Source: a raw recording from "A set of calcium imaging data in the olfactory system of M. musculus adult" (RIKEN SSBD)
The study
In vivo two-photon GCaMP imaging of the adult mouse olfactory system, comparing activity during nasal airflow (natural breathing, artificial sniffing or continuous flow) and during odors at several dilutions.

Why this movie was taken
It is one of a series with amyl acetate/valeraldehyde mixtures under continuous or periodic airflow. Here the label is read as mixture 'AAval' 1:100000 (proportions unknown) with continuous airflow in place of sniff pulses; the odor itself may be pulsed. The signal is thought to come from mitral/tufted cell dendrites in glomeruli (inferred). GCaMP variant not recorded. Both panels show the same 509 x 24 µm strip, 0.66 µm per pixel. Top, gray: fluorescence, fixed contrast, lightly smoothed. Bottom: dF/F against the mean of 41-46 s, 4 µm blur: black no change, red +30%, yellow +80%, white +150% or more, blue -25%, cyan -50%. 188 frames, 0.106 s apart, each the mean of 3 scans, cover 41.0-60.8 s of a 315 s recording. Stimulus times are not recorded; the first of six presentations is inferred to start at about 48 s (roughly 66 frames in). No motion or bleaching correction; detector offset not subtracted. The recording was not chosen for its content and may be uneventful.

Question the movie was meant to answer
Does fluorescence in this strip change around the inferred odor time under continuous airflow, and if so where, when and in which direction?

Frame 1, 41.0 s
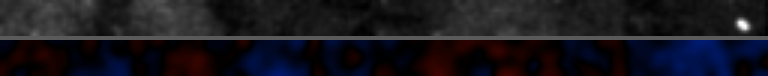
This strip probably crosses several glomeruli at the surface of the mouse olfactory bulb. In each glomerulus, axons of sensory neurons that share one odorant receptor release glutamate onto the apical dendrites of mitral and tufted cells. Depolarization lets calcium in, GCaMP brightens, and those cells carry the output to cortex. Periglomerular and short-axon cells inhibit the dendrites and terminals, so an odor can either raise or lower a glomerulus's calcium. Normally breathing delivers odor in pulses, and airflow alone can drive some mechanosensitive sensory neurons. Here steady flow replaces the sniff rhythm, and the experiment asks whether a very dilute amyl acetate/valeraldehyde mixture still shifts dendritic calcium.

At this moment, about 7 s before the inferred odor, the dendrites sit near their baseline, though one frame cannot show whether they are silent. Moderately fluorescent patches, roughly 50 µm or more across and separated by dimmer tissue, fit glomerular neuropil, though a strip 24 µm wide cannot show whole outlines. Weak rises and dips against baseline are scattered across the strip, consistent with spontaneous activity or photon noise, which dim areas exaggerate. A compact bright body about 10 µm wide near one end could be a juxtaglomerular cell body or an autofluorescent deposit; it shows no clear deviation from baseline.

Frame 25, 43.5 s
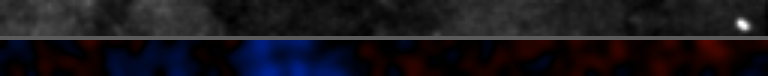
One glomerulus became active on its own, well before the inferred odor. The dendrites in a roughly 70 µm patch, the second from the end opposite the bright body, dipped about 10% below baseline at 41.4 s, rose above it by 41.8 s and peaked at 42.1-42.3 s, at about +12% averaged over the patch and +20% in its most active parts. They were back at baseline by 42.4 s, then rose again more weakly, to about +9%, at 42.7-42.9 s. The rise stayed within the patch, while the adjacent patches stayed flat or slightly low. That fits one glomerular unit better than photon noise. The bright body held its place, arguing against lateral motion, though a small focal shift remains possible.

In other bulb studies, mitral and tufted dendrites within a glomerulus synchronize through shared input, gap junctions and glutamate spillover, often driven by bursting external tufted cells. That probably happened here; airflow-driven input is an alternative. Any odor response must exceed such spontaneous transients.

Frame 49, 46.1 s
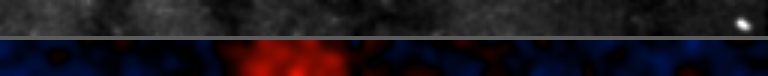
The dendrites of one glomerulus burst repeatedly, still about 2 s before the inferred odor. A resting-dim patch about 65 µm wide, the third from the end opposite the bright body, rose from nearly 10% below baseline at 43.6 s to about +17% on average at 44.0 s and was slightly below baseline by 44.4 s. It fired comparable bursts at 44.9 s (+16%), 45.8 s (+18%) and 46.1-46.2 s (+15-17%). The first three are about 0.9 s apart, but the fourth breaks that spacing. Because the 41-46 s reference includes such bursts, the earlier dip may be a quiet trough rather than inhibition.

At 44.0 s the neighboring second patch and tissue near the bright body also brightened by about 10%, but by 46.1 s the third patch was active alone. Glomeruli therefore sometimes coincide without being locked together, perhaps through shared input or interglomerular circuits; a brief focal shift could explain the joint event. The repeated bursts probably reflect external tufted cells, which burst rhythmically in bulb slices (PMC5776129), or airflow-driven sensory input. In rats, blocking the olfactory nerve left spontaneous bulb firing largely unchanged (PMC3166066), so sensory drive is not required in general.

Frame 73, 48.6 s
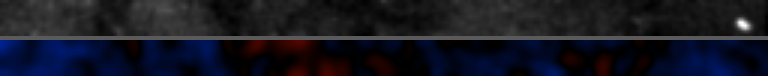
The second glomerulus paused and then burst, while its neighbor kept firing. Dendrites in the second patch fell from near baseline at 46.1 s to about 14% below it at 46.5 s, then swung to about +13% at 46.7 s and again at 47.1 s, as large as this glomerulus's burst at 42.3 s, with a smaller rise at 47.8 s. The first and broad patches did not dim with it and the bright body stayed put, which argues against a general motion or brightness artifact, though local focal drift remains possible. Such a dip requires standing calcium to lose, so these dendrites are probably tonically active; a pause between external tufted cell bursts, or lateral inhibition followed by rebound, could produce it.

The third glomerulus eased to about +5% at 46.3-46.4 s, then fired again at 46.6-46.7 s (+17%), joining the second glomerulus, and at 47.5 and 47.9 s (+12-14%), when the second was near baseline. The two therefore burst both together and apart.

By 48.6 s, just past the inferred odor onset, no glomerulus shows a change beyond this spontaneous range. The slight lows in the first two patches and near the bright body are too weak to call odor-evoked inhibition.

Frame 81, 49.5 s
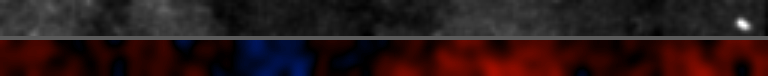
The broad glomerulus on the bright-body side of the strip's middle begins to rise about 1.5 s after the inferred odor onset. Its dendrites had drifted only within a few percent of baseline, at about +5% by 49.2 s and -4% at 49.4 s, before reaching about +12% on average at 49.5 s. Tissue around the bright body reached about +9% at the same moment. Their earlier small excursions, partly out of step, are too close to noise to separate two units.

The first glomerulus has also risen weakly from its earlier low, while the third sits about 3% below baseline. The third's failure to rise argues against a uniform brightness change, though tilt or local focal drift could still contribute; its dip is too small to claim lateral inhibition. The step in the broad glomerulus exceeds that unit's own earlier fluctuations, which stayed within about 7%, so weak odor drive is plausible. It rests on one frame, however, and the other rises match the spontaneous range. A sustained elevation would be stronger evidence for odor.

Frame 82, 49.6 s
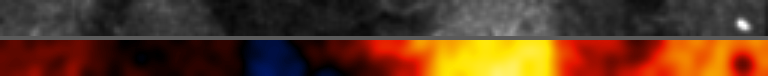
The dendrites of the broad glomerulus on the bright-body side of the middle have switched on together, probably as the odor reached the sensory epithelium. Across roughly 90 µm they jumped from about +12% to about +83% on average, near +100% in places, within one 0.1 s frame, well beyond the earlier spontaneous bursts, and the neuropil also brightened in raw fluorescence. So steep a rise suggests synchronized sensory glutamate release and mitral/tufted firing, perhaps amplified by external tufted cells.

Tissue around the bright body rose to around +50%, probably a second responding unit. Weaker gains in the flanks could be neighboring dendrites or out-of-focus glow. The bright body stayed put and changed less than its surroundings, so it looks largely inactive or autofluorescent. The first glomerulus, at the far end of the strip, rose to about +13%, beyond its own earlier fluctuations, so it is probably a third, weaker responder. The third glomerulus remained slightly below baseline and the second changed little, which argues for selective input rather than a global brightness shift; lateral inhibition of the third is possible but unproven.

The weak rise at 49.5 s now looks like this response's foot, although stimulus timing remains inferred.

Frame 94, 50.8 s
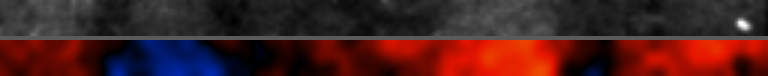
Three odor-activated units fired in two surges, then began shutting down. Dendrites in the broad glomerulus reached about +139% on average at 49.8 s, eased to about +90% at 50.0-50.1 s, surged again to about +133% at 50.3 s, and fell to about +32% by 50.8 s. Tissue around the bright body followed almost exactly at lower amplitude, with peaks of about +93% and +88%. The first glomerulus, at the far end, held +22-30% from 49.7 to 50.6 s with peaks at nearly the same times. That is about four times its largest earlier fluctuation, and the second glomerulus between them did not rise with it, so glow is unlikely. All three probably share a timed drive. The surges are about 0.5 s apart; pulsed odor delivery, residual breathing or network bursting could produce that, though two peaks do not establish a rhythm. A curved process flanking the broad glomerulus brightened in step, perhaps a dendrite joining it. The rapid fall suggests waning input, feedback inhibition and calcium clearance.

The third glomerulus joined only in the second surge, at about +14-22% from 50.1 to 50.6 s. That delay argues against glow and against lasting lateral inhibition, but the size matches its spontaneous bursts. The second fluctuated between about +12% at 49.7 s and -9% at 50.8 s, within its spontaneous range.

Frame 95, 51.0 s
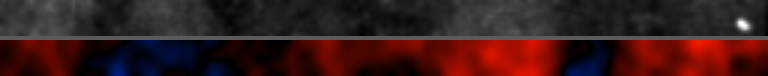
The odor-activated glomeruli keep losing calcium together. The broad glomerulus falls from about +32% to +21% on average, keeping the same proportional pace as over the preceding frames, about a third lost per 0.1 s, so there is no sign of continuing input holding it up. Tissue around the bright body falls from about +25% to +18%, and the first glomerulus from about +13% to +8%. Calcium clearance and slow unbinding from GCaMP after the drive ends would give such a decline; feedback inhibition may have helped end the drive.

Between the broad glomerulus and the bright-body tissue, a strip of dim tissue about 30 µm wide drops to baseline or slightly below, perhaps through local inhibition, but photon noise is exaggerated there. The second glomerulus comes out of its brief low, from about 9% below baseline to 3% below within one frame. A transient pause in tonic firing, or inhibition being lifted, would fit better than lasting suppression, but the change is within this glomerulus's spontaneous range.

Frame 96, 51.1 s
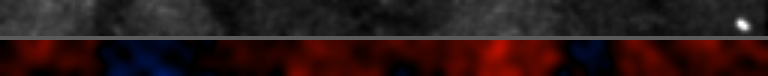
The odor response is now fading in both strongly active units, a little faster around the bright body than in the broad glomerulus. Dendrites in the tissue beside the bright body fall from about +18% to +7% on average within one 0.1 s frame, while the broad glomerulus drops from about +21% to +12%, with its strongest remaining signal, near +20%, toward the center. Waning sensory drive and calcium clearance could explain the decline, with GCaMP's slow unbinding leaving the residual signal. The difference between the units is small, and photon noise in the dimmer bright-body tissue could account for it. Presynaptic inhibition of the sensory terminals may contribute but cannot be separated here.

The second glomerulus is within a few percent of baseline, so its brief low has ended. The first remains weakly raised, at about +7%, the tail of its own response. The dim strip between the two responding units is at baseline, with no sign of inhibition.

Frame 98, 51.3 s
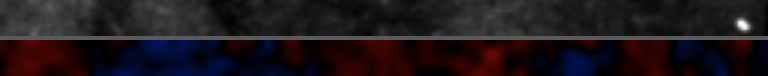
The odor-activated glomeruli have almost returned to rest, so their dendrites are no longer receiving enough drive to hold calcium up. The broad glomerulus falls from about +12% to +8% and then to +4% in 0.2 s, leaving only a small, weak spot near its center. Tissue around the bright body breaks into faint rises and dips around zero, too patchy to call an inhibitory undershoot.

The response has therefore lasted a little under 2 s, and the broad glomerulus's tail halved about every 0.17 s from 50.6 s on. Calcium clearance and GCaMP unbinding could set much of that pace once input stops, whether the odor ended, receptors adapted or feedback inhibition took over.

The second glomerulus is only about 4% low, so no inhibition outlasting the excitation is apparent. The first stays slightly raised, at about +6-8%, and the third drifts back from about +7% to baseline.

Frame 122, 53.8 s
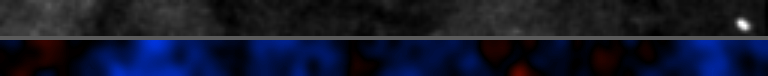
The network has gone back to its own fluctuations, and the odor-activated units have not fired again. Dendrites in the broad glomerulus drift from just above baseline to about 7% below by 53.0 s, then recover, too shallow a dip to establish post-odor inhibition. The first glomerulus's residual elevation, only about 5-7%, ends between 51.8 and 52.0 s. It may be the tail of its odor response, but a rise that small is within its spontaneous range.

The second glomerulus is the most active: it drops about 12% below baseline at 51.5 s, bursts to about +10% at 52.6 s, drops again to about -12% at 53.1 s, returns near baseline at 53.4 s and is about 12% low once more at 53.7-53.8 s. These dips resemble its pre-odor pauses. The third rises only weakly, to about +8% at 51.7 s and +6-10% at 52.9-53.4 s, the second time while most neighbors are low. This favors an intrinsic source, perhaps external tufted cells, over shared input. At 53.8 s the third and the tissue near the bright body are also about 7-8% low, so shared inhibition or slight focal drift is possible; the first and broad glomeruli stay near baseline, arguing against uniform dimming.

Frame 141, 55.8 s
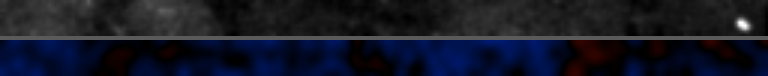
The third glomerulus has fired its strongest spontaneous burst so far, while the odor-activated units stayed silent. Its dendrites swung from about 7% below baseline at 53.8 s to about +25% on average at 54.1 s, reaching +35% in the brightest parts and also brightening in raw fluorescence, across roughly 60 µm with sharp borders. They fell to about +11-13% by 54.4 s, showed a small rise of about +8% at 54.8 s, neared baseline by 55.0 s and then sat slightly low. An external tufted cell burst recruiting the whole glomerulus could explain this, with calcium clearance and GCaMP unbinding, or some further firing, shaping the tail. As at 43.6-44.0 s, a trough came just before the burst, so the 53.8 s dip was probably a pause rather than lasting inhibition.

The second glomerulus regained baseline at 54.4-54.8 s without a clear burst, dropped to about 12-14% low at 55.2-55.4 s and recovered to slightly above baseline by 55.7 s, consistent with its own tonic activity and pauses. The broad glomerulus drifted only slightly low, by less than 10%. The third's spontaneous range is therefore wider than it first looked, but the broad glomerulus's odor response remains several times larger.

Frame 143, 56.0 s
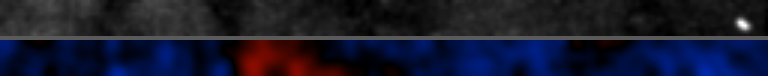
The third glomerulus has begun to fire again, alone, about 2 s after the start of its previous burst. Its dendrites were about 4% below baseline at 55.9 s and reached about +8% on average by 56.0 s, with up to +16-18% in the most active parts, also gaining raw fluorescence. A rise within one 0.1 s frame points to many dendrites depolarizing nearly together, probably recruited by external tufted cells. The burst stops sharply at the border with the second glomerulus but tapers on the other side, perhaps because fewer active dendrites lie in the plane there.

The second glomerulus dipped about 8% at 55.9 s and stayed slightly low, so it shared neither the drive nor a clear rebound. The odor-activated broad glomerulus and the tissue near the bright body are each about 10% low, and a weak rise on the flank between them faded. Slight lows across much of the strip could reflect slow bleaching, focal drift or a burst-raised reference, so they do not establish post-odor inhibition.

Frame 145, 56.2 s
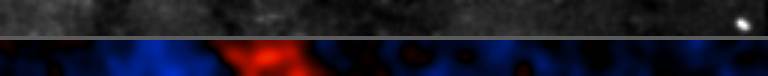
The third glomerulus's burst spreads through the patch and then concentrates at its center. Its dendrites climb to about +16% on average at 56.1 s and hold at about +14% at 56.2 s, while a central hot spot reaches +30-35%, close to the brightest parts of the 54.1 s burst although the patch average is lower. The hot spot, some 20 µm across, matches short streaks that brighten in raw fluorescence, probably a dendritic tuft or a juxtaglomerular cell's processes carrying more calcium than the surrounding neuropil. Continued external tufted cell firing could sustain it, though GCaMP's own rise time contributes.

Activity shifts slightly toward the second glomerulus while the far edge weakens; the bright body stays put, so lateral motion is unlikely. The second glomerulus falls to about 12% low, consistent with lateral inhibition or its own pause. The broad glomerulus and bright-body tissue move back toward baseline, which bleaching alone cannot explain and which weakens any case for lasting post-odor inhibition.

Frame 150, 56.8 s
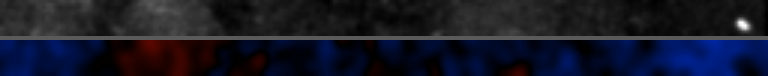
Activity has passed from the third glomerulus to the second, with one falling silent just before the other became active. Dendrites of the third fell from about +14% on average to +6% at 56.4 s and slightly below baseline by 56.5 s, settling about 8% low by 56.7 s. Decay this fast fits calcium clearance and GCaMP unbinding once drive stops. The central streaks dimmed too, so the hot spot was part of this burst.

The second stayed about 10% low until 56.5 s, regained baseline at 56.6 s and reached about +8% by 56.7 s, easing to +5% at 56.8 s. It filled its territory to a sharp border and brightened in raw fluorescence. Rebound from lateral inhibition could explain the handoff. But it did not burst after the third's larger 54.1 s burst, and the two rose together at 44.0 s, which argues against strict alternation; independent bursting remains possible.

The odor-activated broad glomerulus stayed slightly low. Tissue near the bright body dipped about 11% at 56.8 s, too weakly in dim tissue to call inhibition.

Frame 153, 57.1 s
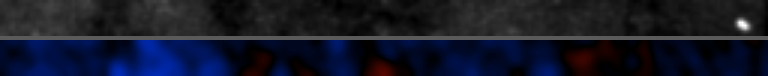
The second glomerulus has shut off, and its dendrites are losing their standing calcium as well as the burst's. They fall from about +5% to near baseline by 56.9 s, then to about 11% low by 57.1 s, dimming in raw fluorescence too. The drop below baseline again implies a pause in tonic firing, either after its own burst or through inhibition.

Part of the third glomerulus may have fired briefly as the second fell: at 56.9 s a spot some 25 µm wide reached about +10-15%, and it was gone at 57.0 s. A few dendrites or one tuft could have fired without recruiting the whole unit, but one frame in dim tissue leaves noise equally possible, so it is weak evidence for mutual inhibition.

The broad glomerulus stays slightly low. Tissue near the bright body recovers from about 11% low to 5% low at 57.0 s and 2% low at 57.1 s, making its dip transient. A weak rise on the flank between them at 57.1 s is not yet distinguishable from noise.

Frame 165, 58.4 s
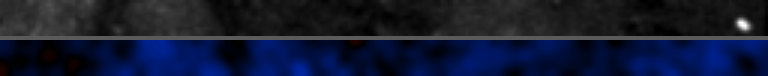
The second glomerulus has fired another short burst about 0.8 s after its last and fallen quiet again. Its dendrites recovered from about 13% low at 57.2 s to near baseline by 57.3-57.4 s, reached about +11% on average across roughly 60 µm at 57.5 s, and were about 12% low again by 57.9 s, staying roughly 6-12% low afterward. Raw fluorescence rose too, most in a small spot and a fine process at the border, perhaps a tuft or juxtaglomerular cell. Trough, burst, trough fits external tufted bursting on tonic firing, with pauses set intrinsically or by inhibition.

The near edge of the third glomerulus rose weakly with it, which weakens the idea of mutual inhibition, though out-of-focus glow could contribute. The flank between the broad glomerulus and the bright body was weakly raised at 57.3 s and again at 57.9 s; small rises there at 46.4 and 47.5 s suggest a small active unit rather than noise alone.

By 58.4 s most of the strip sits slightly low. Shared quiet, bleaching or focal drift could explain that, and the odor-activated units have not fired again.

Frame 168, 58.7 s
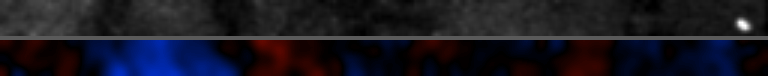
The shared quiet has broken up glomerulus by glomerulus, with the second going quieter as its neighbors became weakly active. The first glomerulus moved first: its dendrites rose from slightly low at 58.5 s to about +5% at 58.6 s, stopping near its edge, and were only patchily raised at 58.7 s. By 58.7 s the third had gone from about 9% low to about +4% on average, with some parts near +10%, while the second fell from about 7% to 12% below baseline. Lateral inhibition from active neighbors could deepen that pause, but the second has made similar dips alone.

The broad glomerulus recovered from about 8% low to baseline, with a weak rise on one edge, and the small unit on its bright-body flank became active again. So quick a recovery shows that bleaching did not cause most of the 58.4 s low; shared quiet or brief focal drift remains possible. These rises are at or below the size of earlier spontaneous bursts and fall far below the odor response.

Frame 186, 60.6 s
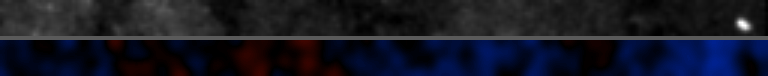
The second glomerulus has dipped and the third has burst, while the odor-activated units stay silent. Dendrites of the third lost their weak elevation by 58.8 s and sat about 5-8% low until 60.1 s. They were at about +5% at 60.2 s, reached about +20% on average at 60.3 s across roughly 55 µm, also gaining raw fluorescence, and by 60.6 s only about +3% remained. An external tufted cell burst recruiting the whole unit would fit, with fast calcium clearance once drive stops. The second fell to about 13% low at 60.2 s, just as the third began to rise, was still about 5% low during the third's peak and regained baseline by 60.6 s. Lateral inhibition could do this, but the dip began before the third rose, so its own pause fits as well. The first glomerulus rose weakly at 60.4 s, after the second's low, so a general focal shift is unlikely.

The second had also recovered from its 58.7 s dip by 59.3 s without a rebound burst, which weakens rebound as a rule.

The broad glomerulus stays about 3-8% low and tissue near the bright body mostly 1-9% low, perhaps from reduced tonic activity, bleaching, drift or the burst-raised reference. So far, the clear odor-timed change is the brief, selective excitation at 49.5-51.3 s of the broad glomerulus, the bright-body tissue and, more weakly, the first glomerulus; lasting inhibition is not established.

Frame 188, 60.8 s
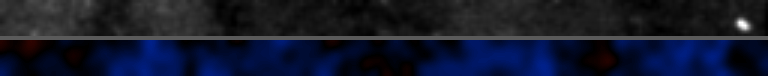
The third glomerulus has ended its burst and the second has lost calcium alongside it, so the recording closes with both between bouts of spontaneous activity. Dendrites of the third slipped from about +3% at 60.6 s to about 5% low by 60.8 s. The second, near baseline at 60.6 s, fell to about 4% low and then 8% low within 0.2 s, dimming slightly in raw fluorescence. Reduced tonic firing could explain this; because the two declined together, inhibition of one by the other's burst is not needed.

The broad glomerulus deepened slightly to about 9% low, and tissue near the bright body stayed about 9-13% low. The first glomerulus and the small flank unit stayed at baseline with weak raised spots, which argues against purely uniform dimming, but drift, bleaching and the burst-raised reference still prevent calling the lows inhibition. None of the odor-activated units has fired again, so their response remains brief and selective.

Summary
Each glomerulus pools sensory axons carrying one receptor type onto mitral and tufted dendrites, whose calcium GCaMP probably reports here. Local interneurons and external tufted cells shape that activity. Before the inferred odor time (41-48 s), the dendrites were not silent. Averaged over each patch, the second glomerulus burst to about +13% and the third to about +18%, sometimes together and sometimes apart, and the second also dipped 10-14% below baseline, which implies tonic activity.

At 49.5-49.6 s the broad glomerulus switched on almost as a unit, together with the tissue around the bright body and, more weakly, the first glomerulus. The broad unit reached about +139% at 49.8 s, eased, surged again to about +133% at 50.3 s and was nearly at rest by 51.3 s. Its tail halved about every 0.17 s. Waning input, adaptation or feedback inhibition could have ended it.

Spontaneous activity then continued, with the third glomerulus reaching about +25% at 54.1 s and firing again at 56.0-56.2 and 60.3 s. The odor-activated units did not respond again, and by 60.8 s much of the strip sat up to about 10% low.

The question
The movie answers mostly. Fluorescence clearly rises, selectively, about 1.5 s after the inferred onset: strongly in the broad glomerulus on the bright-body side of the middle, to about +90% near the bright body, and to about +30% in the first glomerulus at the far end, whose earlier fluctuations stayed within about 10%. The frames from 49.5 to 51.3 s show it. The third glomerulus joined only with the second surge, at up to +22%, which is within its spontaneous range. Other trials at this site, a second continuous-flow trial with the companion mixture and two with periodic airflow, show the same three responders starting between 48.7 and 49.2 s, so the response is reproducible and odor is the likely cause.

No decrease can be tied to odor. Similar dips preceded it, and late lows could reflect bleaching, focal drift or a burst-raised reference. Without recorded stimulus times or a blank trial, the cause is not proven.

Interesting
1. The response had two surges, about 0.53 s apart, in all three responders despite continuous airflow. The other continuous trial shows two surges with the same spacing, so they are not chance, yet neither continuous trial shows the strong, steady sniff rhythm of the periodic trials before the odor. Pulsed odor delivery, residual breathing or network reverberation could pace them. I am confident of the two peaks but not of their source. Recording respiration and odor concentration across all six presentations, and varying odor pulse length, would test this.

2. The second and third glomeruli differ in what drives them. In the periodic trials the second follows each artificial sniff strongly while the third barely does, so the second is probably airflow-sensitive and the third's irregular bursts are more likely intrinsic, perhaps from external tufted cells. Elsewhere, airflow-evoked responses were reported in about half of glomeruli in sensory axons (PMC13116878), and in rats bulb spontaneous firing survived olfactory nerve block (PMC3166066). I am fairly confident of the difference but not of the cells. Stopping the airflow and blocking sensory input would separate the sources, and recording external tufted cells would test the driver.

3. The second glomerulus repeatedly lost calcium, sometimes while the third was active (56.2, 60.2 s). That could suggest lateral inhibition, but outside the odor response the two show no reliable opposition (correlation about +0.1, within chance), and they also rose together (44.0, 46.7 s). Independent activity is the simpler reading. Cross-correlation over the full 315 s, then GABA receptor block or optogenetic activation of the third, would test it.

